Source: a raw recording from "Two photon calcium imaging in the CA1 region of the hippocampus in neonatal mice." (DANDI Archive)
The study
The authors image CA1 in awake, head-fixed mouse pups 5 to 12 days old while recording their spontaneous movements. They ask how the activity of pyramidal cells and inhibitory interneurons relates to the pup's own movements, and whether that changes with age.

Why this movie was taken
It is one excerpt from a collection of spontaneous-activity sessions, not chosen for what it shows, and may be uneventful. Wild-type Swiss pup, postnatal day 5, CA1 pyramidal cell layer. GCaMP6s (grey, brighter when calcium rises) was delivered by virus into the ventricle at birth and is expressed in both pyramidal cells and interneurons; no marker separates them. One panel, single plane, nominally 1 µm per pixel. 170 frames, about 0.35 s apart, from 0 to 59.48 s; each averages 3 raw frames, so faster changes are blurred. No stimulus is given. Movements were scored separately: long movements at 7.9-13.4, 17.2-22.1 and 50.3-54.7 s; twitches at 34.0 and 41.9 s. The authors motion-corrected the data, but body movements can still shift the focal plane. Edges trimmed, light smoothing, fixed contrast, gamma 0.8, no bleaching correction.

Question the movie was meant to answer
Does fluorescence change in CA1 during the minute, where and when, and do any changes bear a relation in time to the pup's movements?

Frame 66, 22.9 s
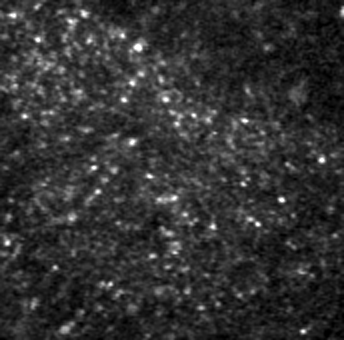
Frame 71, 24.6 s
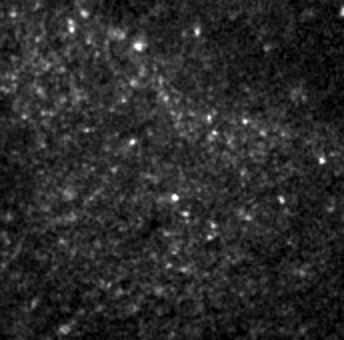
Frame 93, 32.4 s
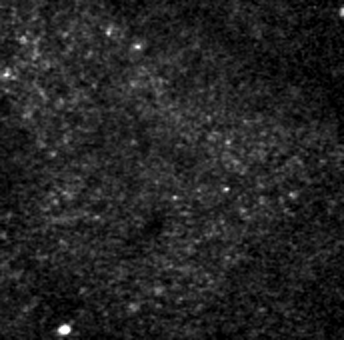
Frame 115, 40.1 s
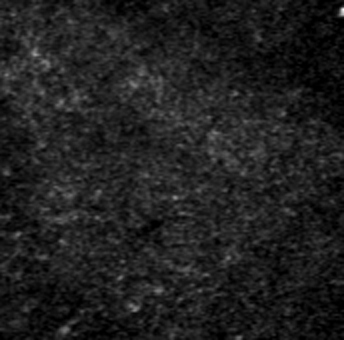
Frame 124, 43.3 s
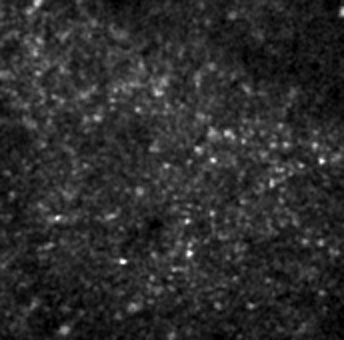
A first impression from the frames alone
The same scattered sites light late in, or after, two separate long movements and outlast the shared burst. Seen: at least seven sites bright at about 22.9-24.6 s are bright again, within a few micrometres, at 54-59.5 s: one in the upper left corner, one just below it in the upper left layer, the upper-row site, one in the left-central layer, the one just above the dark gap and two in the right layer. In both cycles they stay lit while most neighbours fade. They become prominent roughly 4-7 s after movement onset, not at the peak. Their order is not fixed: the left-central site lights near the stop of movement 2 but only by about 57 s in cycle 3. The late set at 13.4-16.2 s after movement 1 looks different. Inference: CA1 at P5 may hold a late-active group that fires as the shared burst and movement end, possibly interneurons, early-born hub-like cells or a recurring assembly. The main alternative is that the same focal plane returns when the pup settles, so the same brightly expressing structures reappear.

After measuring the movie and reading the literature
Twelve long-lit sites recur after two movements
In one five-day-old mouse pup's hippocampus, 12 of 495 bright sites were still lit late in or after two of three long movements (about 3 expected by chance), while the sites lit at the burst peaks hardly repeated; most of the 12 began during the movement rather than when it stopped, and their cell type is unknown.

Three tests that this finding needs could not be run: the whole session, unclipped data and a cell-type or plane marker. Two that were run came out partly against it: four other movies do not clearly repeat it, and the recurring sites are ones that clip at display maximum.

Within this movie the recurrence is real at site level. When the pup makes a long movement, CA1 lights in a shared burst that fades over about ten seconds. Of 495 sites, 58 are lit late in cycle 2, 28 late in cycle 3 and 12 in both, against 3.3 expected. Controlling for brightness in one cycle leaves 12 against 6.8 or 7.6; restricting to sites active in both makes it marginal (p 0.005-0.08). Of the 20 strongest sites, 10 are shared late and 1 at the peaks. Positions match within about two pixels. Movement 1 has a largely different late set. So one movement pair of three shows it clearly.

The timing needs correcting. Seven of the 12 are already lit at burst peak 2 and five at peak 3. They half-rise about one second later than other active sites, and only 1 of 12 and 4 of 12 do so after movement ends. They outlast the burst; they do not mostly start at its end.

The focal-plane alternative fails as sole cause: none of the 12 is lit in rest periods whose texture matches the late frames. A plane shift at burst peaks might still reduce peak-peak overlap.

Could processing make it? Averaging three raw frames blurs onsets by 0.35 s but cannot create recurrence. A single plane may merge cells at different depths. Clipping lengthens bright events and helps select these sites: none remains when clipping is limited to one second, though few bright sites survive that cut. The one-minute excerpt limits the test to three movements.

What was seen is a small, bright, long-responding set that recurs. Why it recurs is untested. Interneurons are plausible: PMC7438055, from the same laboratory, describes plateau-like interneuron transients, and the source finds interneurons more often active after movement. Silence of all 12 in movement 1 and at 43 s, and unremarkable spot size, argue against a simple version. Early-born hubs are too rare.

In equal-number tests the same pup's other movie leans the same way (2.5 late against 1.4 peak sites shared), the P8 movie slightly so (3.0 against 2.4), and two other P5 pups the opposite way (3.4 against 4.9; 1 against 3). Recurring motifs at P3-4 are already in print. What is left as new is the late-against-peak contrast in one movie: a modest lead.

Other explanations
1. Same focal plane returns and static bright structures reappear: about 7% as sole cause. Against: 0 of 12 are lit at 2-7 s and 46.5-50 s (median 0.5), when background texture matches late cycle 3 (r 0.64-0.72) about as well as late cycle 2 does (0.65-0.69). For: texture correlation with rest falls to about 0.5-0.6 at burst peaks, so a peak-time plane shift may lower peak-peak overlap; activity also alters texture, and no calcium-independent marker exists to separate them.

2. Assembly that fires as movement stops: about 10%. For: late-only correlation block; 4 of 12 post-offset half-rises in cycle 3. Against: 1 of 12 in cycle 2; 7 and 5 of 12 already lit at the peaks; 0 of 12 in movement 1.

3. Brightness, expression or clipping keeps the same strong cells above threshold: about 20%, and a contributor in any case. For: the shared sites are clipped ones; both-active stratified p mostly 0.05-0.08. Against: one-cycle amplitude control still gives excess (p 0.0004-0.009 at threshold 10); duration differs at matched amplitude.

4. Early-born GABA hub cells as the whole group: under 3%. About 1% of GABA cells, about one per section at P7 (PMC7486410).

5. Coincidence of one movement pair: cannot be excluded; it needs the whole session.

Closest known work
Nearest: PMC7438055 (DeepCINAC, opened by keyword; same laboratory). Same: hippocampal interneurons described as having a higher signal followed by a plateau. Differs: a detection method; no recurrence across movements in the passages read.

PMC9363116 (source, opened). Same: movement-triggered P5 bursts, interneurons recruited more. Differs: no cell-by-cell recurrence or offset analysis found.

PMC9762703 (opened by keyword; developing CA1 in vivo). Same: recurring cellular activation motifs already at P3-4 (5.9 per field), near-random burst recruitment at P11. Differs: mostly under nitrous oxide; not tied to late or post-movement phases in the passages read.

PMC7486410 (opened by keyword; early-born GABA hubs). Same: hubs in neonatal bursts. Differs: very sparse; in vivo data from adults.

Left as new: only the contrast, in one movie, that late sites recur between two movements (12 against 3.3 expected) while peak sites do not exceed chance (1 of the top 20). PMC11082381 appeared in search and was not opened.

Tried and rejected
- Spatial-shift null on total fluorescence: late overlap strong, but rest windows also overlap because static structures remain; replaced by baseline-subtracted traces.
- Focal-plane return as sole cause: rejected.
- Lateral drift and duplicated frames: rejected.
- Position mismatch between cycles: rejected, 11 of 12 within 1.1 px.
- Window choice: overlap persists in all 12 window pairs tried, weakest 14 against 7.9 and 2 against 0.7.
- Independence from clipping: not established.
- Spot size as an interneuron cue: no difference.
- Registration of the same-pup movie: failed.
- Generality over four other movies: not established.
- First trace script ran out of memory, rerun as a check.
- Searches found no paper on a recurring late post-movement set in neonatal CA1; they cover titles and abstracts of open papers only.
- Not runnable here: whole session, unclipped data, red marker, volumetric imaging.

